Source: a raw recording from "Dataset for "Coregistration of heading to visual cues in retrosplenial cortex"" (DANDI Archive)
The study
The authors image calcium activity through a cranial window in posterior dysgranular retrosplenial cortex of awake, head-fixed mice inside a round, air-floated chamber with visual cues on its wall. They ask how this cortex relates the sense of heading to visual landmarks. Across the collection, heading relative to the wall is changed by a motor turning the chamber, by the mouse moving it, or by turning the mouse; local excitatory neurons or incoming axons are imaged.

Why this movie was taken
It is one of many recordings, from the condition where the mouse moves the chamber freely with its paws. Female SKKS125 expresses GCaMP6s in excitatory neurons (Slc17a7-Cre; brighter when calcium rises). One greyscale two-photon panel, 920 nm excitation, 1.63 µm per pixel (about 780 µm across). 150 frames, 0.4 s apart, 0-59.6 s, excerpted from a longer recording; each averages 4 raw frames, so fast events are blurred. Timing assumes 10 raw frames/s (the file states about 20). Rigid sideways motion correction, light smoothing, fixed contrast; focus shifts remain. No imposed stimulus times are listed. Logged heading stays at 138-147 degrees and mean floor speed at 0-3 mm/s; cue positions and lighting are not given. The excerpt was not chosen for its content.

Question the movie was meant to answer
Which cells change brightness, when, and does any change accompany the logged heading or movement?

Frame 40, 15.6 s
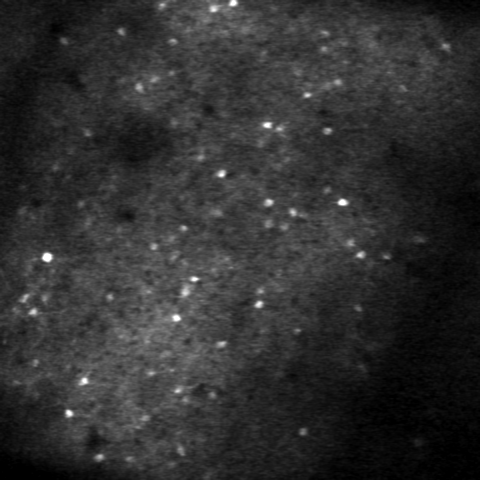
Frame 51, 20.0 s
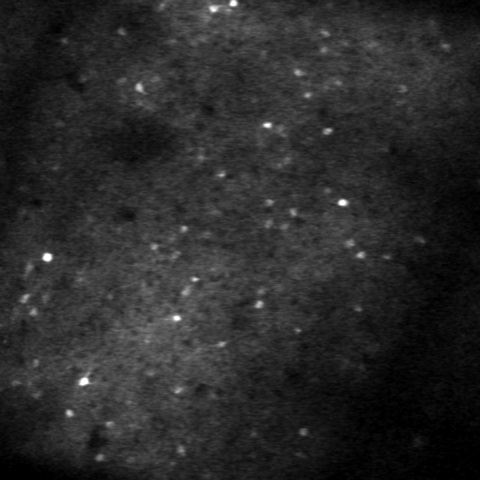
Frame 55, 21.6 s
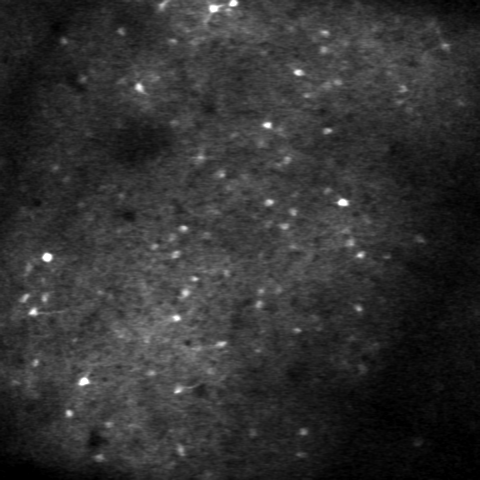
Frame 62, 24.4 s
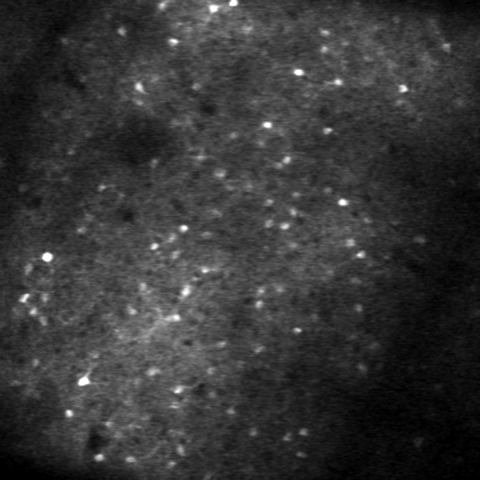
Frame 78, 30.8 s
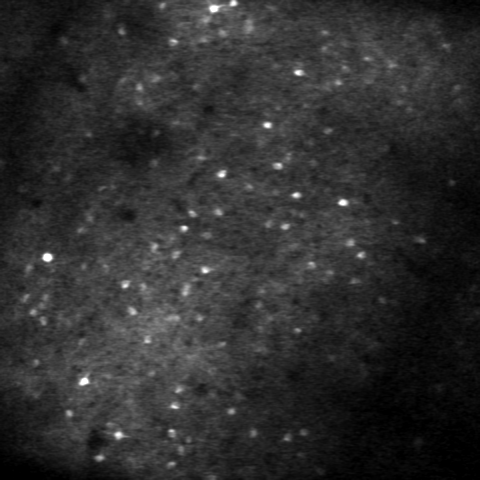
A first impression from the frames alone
One neuron holds a plateau for about 29 s that starts and ends abruptly and outlasts population dips. After a separate short flare near 4.8 s, the neuron is faint at 15.2 s, bright by 15.6 s, and stays among the brightest cells in every sampled frame to 44.0 s. It is clearly dimmer by 45.2 s and never regains that level. It stays high through the population dips near 20 and 30.8 s, with its process visible for much of that time. GCaMP6s decays over a second or so, so one burst cannot sustain this. Likely explanations are sustained firing, a dendritic plateau, or a bistable up-state. The notes describe the onset and persistence but miss the bounded plateau and its offset. Heading was almost fixed, so a persistent 'held heading' signal should not have ended at 45 s unless another input changed.

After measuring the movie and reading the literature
A brain cell stays bright for half a minute
In a mouse sitting almost still, one cortical nerve cell brightened in steps, stayed bright for nearly half a minute and then faded over several seconds; 2 of 240 other measured cells followed the same course, so part of the signal is probably shared between cells, though its cause was not tested.

What cannot be tested comes first: there is one event in one 60 s excerpt, with clipped pixels and no pupil, whisker or paw record, so the cause is open.

The neuron does stay bright for a long time. It flares at 3-6 s, falls back, and is elevated from 15.6 to about 45 s. Its process, much dimmer than the soma, rises from 0.038 to 0.095 and falls to 0.058 with it, so the elevation is not just clipping. Averaging four raw frames may hide separate bursts, but would not create the rise.

Two parts of the first description fail. The edges are not abrupt: the cell steps up at 13.2 s, jumps at 15.6 s, and reaches its level near 18 s; it slides from about 36 s, falls mainly at 43-46 s, and sinks until about 50 s. The square look owes much to saturation, about 36 pixels per plateau frame. Nor is it unusual: 8 of 187 bounded cells, this one included, hold elevations of at least 25 s.

The most informative result is that 2 of 240 other cells share all five features of its time course, one of them 515 um away. That cell's frame-to-frame changes correlate with the target at 0.58. Searching all 240 cells with shifted or reversed target traces never gave as much (0 of 260, maximum 0.45), and removing population-wide change or the onset steps leaves it first. Shared input is the simplest reading, but it is inferred, and something private to the cell may still help hold the state.

Several measurements limit this. The number of cells with r>0.7 (20 of 240) is within chance for such slow traces, so a larger ensemble is not shown. Within the plateau alone the raw correlation is 0.28, only 12th of 240. The companion falls 2 s later. At 15.6 s, 30 of 240 cells rise and 4 fall and the whole frame brightens, so a small focus or population-wide step may contribute; my texture test failed its blur control and cannot exclude it. None of 16 near neighbours follows the target.

Heading is an unlikely explanation: it is about the same in much of the plateau and at its end. Long elevations of 20 s or more occur in 3 of 5 other movies, but a link with stillness is not established.

The source paper, in the passages read, does not discuss this. The nearest opened paper reports persistent firing over tens of seconds in presubicular cells. What remains is one shared event in three cells: a modest new case of a known kind. At 20 Hz all durations halve.

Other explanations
1. Cell-private bistability or dendritic plateau (about 20% as main cause). For: soma and process rise together; flat top; shared fast changes do not exclude an intrinsic contribution to holding. Against: two cells share the stepwise course; gradual end; clipping. Soma-process co-variation also fits ordinary firing or optical spill-over. Not tested directly.
2. Held-heading firing (about 10%). For: 14% of cells are heading-tuned in this paper; soma vs heading r=0.55. Against: both are slow traces; heading spans 9 degrees and is about 145-147 both in much of the plateau and at its end. A drifting internal heading was not tested.
3. Focus shift as main cause about 4%; as a small contributor at onset about 20%. For: at 15.6 s 30 of 240 cells rise and 4 fall, and whole-frame brightness rises from 0.132 to 0.145 and to 0.157 by 16.4 s. This could also be true activity. Against: offset is 25 up, 25 down; 0 of 16 neighbours copy the trace. Texture showed no unusual step, but a deliberate blur did not lower that measure, so it is no evidence against an axial shift.
4. Arousal, whisking or paw movement: overlaps with shared input, untested; mean floor speed is 0-3 mm/s.
5. Time base: if the stated 20 Hz is right, the plateau lasts about 15 s.
6. Averaging and excerpting: averaging 4 raw frames hides bursts shorter than 0.4 s, so dense bursts can look continuous; clipping flattens. Neither, nor the rigid registration, would by itself create a soma-and-process rise lasting 75 frames. The 60 s excerpt cannot show how often it happens.

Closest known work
Nearest opened: PMC5524997 (passages), which states that presubicular head-direction cells fire persistently at a held direction and that pyramidal cells can sustain firing over tens of seconds. Same: duration. Differs: region, slice work; heading tuning of this cell is unknown. Left as new: only one such event, shared by 3 cells, in dysgranular retrosplenial cortex.
PMC10781645 (passages): minute-scale entorhinal sequences continuing through immobility; not observed in visual cortex or parasubiculum. Same: slow activity not tied to locomotion. Differs: region, periodic sequences, long sessions.
PMC10932540 (passages): retrosplenial and thalamic head-direction signals drift together in darkness; tetrodes, not single-cell plateaus.
PMC10686558 (passages): retrosplenial neurons have diverse, long history time constants in a task, and it cites persistent retrosplenial population activity.
PMC10082791: same data, heading tuning; no plateau analysis in passages read.
PMC8813889 (cited in PMC10686558): not in the open collection, not read. PMC5557927 and PMC3535347: opened by keyword, no relevant passage found.

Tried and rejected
Abrupt onset and offset: not supported by frame-by-frame traces. Uniqueness: not supported. A large co-active ensemble and slow turnover between ensembles, claimed in my first draft: withdrawn, because the r>0.7 count is within its null. Texture as a focus test: blur control failed, negative result not counted. Deconvolution finding input in nearly every plateau frame: not counted as evidence for continuous spiking, because the trace is partly clipped and a non-negative fit turns noise into events. Dependence on stillness: runs >=10 s are 12-13% of cells in this still movie and 8% in the still half of 728, but also 8% in the moving half of 724, with 1-6% elsewhere; not established. The first ROI was a wrong cell.

